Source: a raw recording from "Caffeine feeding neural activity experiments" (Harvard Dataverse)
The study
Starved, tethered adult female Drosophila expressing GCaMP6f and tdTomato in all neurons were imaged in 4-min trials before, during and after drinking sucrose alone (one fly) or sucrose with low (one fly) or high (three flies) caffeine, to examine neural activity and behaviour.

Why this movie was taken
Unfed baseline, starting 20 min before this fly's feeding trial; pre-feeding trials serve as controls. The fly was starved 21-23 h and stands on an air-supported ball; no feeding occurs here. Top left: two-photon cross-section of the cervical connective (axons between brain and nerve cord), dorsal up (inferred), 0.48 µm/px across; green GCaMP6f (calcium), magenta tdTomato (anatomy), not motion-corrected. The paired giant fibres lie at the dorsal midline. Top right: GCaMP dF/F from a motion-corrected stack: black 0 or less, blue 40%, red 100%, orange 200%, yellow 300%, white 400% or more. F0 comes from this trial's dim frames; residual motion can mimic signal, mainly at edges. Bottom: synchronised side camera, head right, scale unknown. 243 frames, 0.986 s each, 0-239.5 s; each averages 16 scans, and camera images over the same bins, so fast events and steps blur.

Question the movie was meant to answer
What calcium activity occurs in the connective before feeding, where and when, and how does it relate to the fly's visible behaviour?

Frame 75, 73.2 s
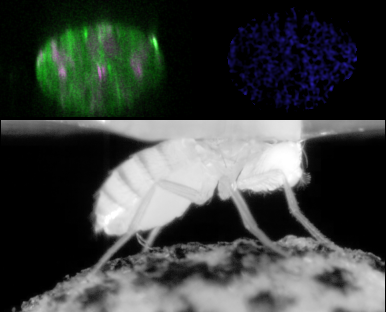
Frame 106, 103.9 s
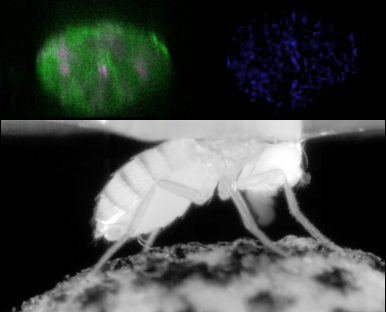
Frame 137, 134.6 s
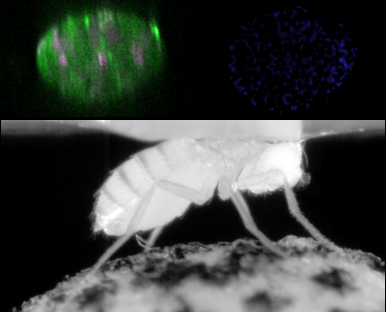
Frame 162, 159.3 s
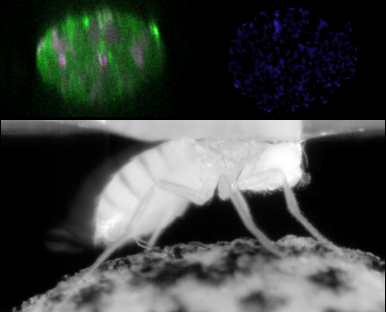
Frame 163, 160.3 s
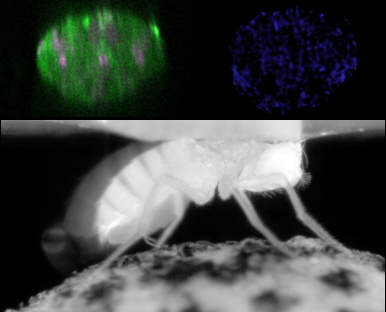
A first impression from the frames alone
A mid-depth midline axon group brightens early in a food-free proboscis train, then adapts while the train continues. Seen: in sharp, retracted-proboscis bins the profile's GCaMP is about 30% above its pre-train level at 102.9 s and 40-45% above at 104.9-106.9 s, with tdTomato unchanged. It falls to about 15% by 116.8 s and is lost by 120.7 s, although full extensions go on to 121.7 s. The midline streak shows clearly at 108.9 s. Repeated movement should give a repeated artefact, not one that declines. Known: proboscis motor neurons lie in the head, and some ascending axons ramp up over extension trains and plateau. Inference: this group instead peaks early and adapts, so it may signal train onset, arousal or an adapting body report, or be a descending command that primes the body for feeding. Earlier notes report a weaker rise of the same profile during a train in another unfed trial of this fly.

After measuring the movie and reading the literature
Midline neck axons brighten during unfed proboscis bout
In one hungry fly, a small group of axons in the middle of the neck brightened in both recorded bouts of sticking out its mouthparts with no food present, peaking early and fading in one bout but building up and then stopping in the other, and nothing similar was seen in a second fly.

What cannot be tested comes first: pan-neuronal labelling does not show whether these axons ascend or descend, and one-second bins do not resolve single extensions. Identity, cause and function are open.

Starved flies at rest often extend the proboscis repeatedly without food. Here a train, about one extension every 2 s, runs from 101.9 to about 125 s, after isolated extensions at about 58, 63 and 80 s and a weaker one at 96 s. The claim is that a small midline axon group, halfway down the connective, brightens early and then adapts.

The brightening is seen. After aligning every frame to the tdTomato anatomy, GCaMP at this spot was 30-39% up in the retracted bins at 102.9-106.9 s, with pre-train scatter of 2.5% and almost unchanged tdTomato. The five strongest of 218 windows across the cord all sit at this spot. The authors' registered dF/F panel shows the rise too. Three of three isolated extensions gave no step; the one at 96 s is ambiguous. A neighbouring red profile dimmed at onset, so the plane moved slightly, but it also dims at other times without such a green rise.

The fade is seen in my registration and survives division by whole-cord GCaMP, eight of eight window placements and a fit allowing for small shifts. Its meaning is insecure. In the authors' panel one midline window stays nearly level to about 117 s, while a lower one falls partly. Tissue drifts over the same seconds. Extensions weaken near the end. Averaging 16 scans per bin against a cycle of nearly two bins could also alter how much of each calcium transient is caught; this was not excluded. Binning and projection alone would not make a rise confined to one spot in one channel.

Across trains, the rise is in two of four and the early peak in one of four. In this fly's later unfed trial the profile builds over about 6 s to 19-25%, holds to 109.8 s and is gone by about 112 s, while weaker extensions go on to about 119 s. Two of two trains in the sucrose fly show none, though homology there is a guess.

The nearest published result is the PE-AN class: active in trains, ramping, with a plateau by the seventh extension. Build-up fits; the loss during continuing extensions does not. The source paper, in the parts I read, does not analyse extensions.

My judgement: a real train-related midline calcium signal in one fly (about 85%), most simply another case of known proboscis-train signalling. Adaptation as a neural property is about 40% likely.

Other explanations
Motion or plane change producing the rise (about 12%). For: neighbouring red (x104) and green (x108) profiles change within about 2 s of the rise. Against: tdTomato at the spot is flat; the x104 spot is also low at 0-40 s and parts of 175-240 s without such a rise; it stays low while the GCaMP spot fades.

Registration or slide producing the fall only (about 35%). For: vertical drift during 109-123 s and the flatter authors' panel. Against: the largest step (106.9 to 108.9 s) occurs with under 1 px change.

Weaker or fewer extensions late in the train producing the fall (about 20%). For: extensions weaken after about 118 s here and after about 111 s in trial 003, where the signal ends. Against here: bin brightness is steady (132-145) to 117.8 s. Extensions within a bin are not resolved.

Arousal or general movement (about 10%). Against: no comparable rise of this spot when abdomen and legs move at 159-165 s, though the dorsal midline rises then.

Descending feeding command (about 10%). The pre-extension rise is not beyond other excursions in the trial, and a weaker extension at 96-97 s precedes it.

The first, fourth and fifth overlap little; the second and third concern only the fall, so the figures do not sum to one.

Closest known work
PMC10076225 (opened), the nearest: Chen et al. 2023. Thoracic cervical connective imaged with GCaMP6f/tdTomato. PE-ANs (SS31232) are active in spontaneous extension trains, ramp up, plateau by the seventh extension (25 trains, eight animals) and are best modelled with a window over 10 s. Same: response to trains at rest that builds over extensions. Differs: sparse identified line; ramp and plateau. Left as new here: an early peak and fall in 1 train, and a stop before the end of extensions in a second train, both in one fly.

PMC9411199 (opened): source paper; same recordings, no extension analysis in the parts read.

PMC11446846 (opened, passages): FG and BB halting neurons are recruited in the context of feeding, downstream of sugar pathways. A candidate by context only; the passages read do not record connective axons during food-free trains.

PMC6197219: word search for proboscis found no match.

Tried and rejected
- Peak-tracked spot: jumps to neighbouring profiles when the spot is dim, so only retracted bins are useful.
- Reading extended bins: registration too poor (0.92-0.97); the apparent alternation between bins cannot be separated from deformation.
- First search for the panel peak landed on the dorsal surface and was redone within the midline.
- Dorsal rise at about 105-119 s: lies near the edge and alternates with tissue movement; not pursued.
- Low-caffeine and fed movies: no train usable for comparison was apparent.
- Missing tests that the data here do not allow: raw 16 Hz alignment to single extensions, all trials and flies, feeding trials, sparse lines.

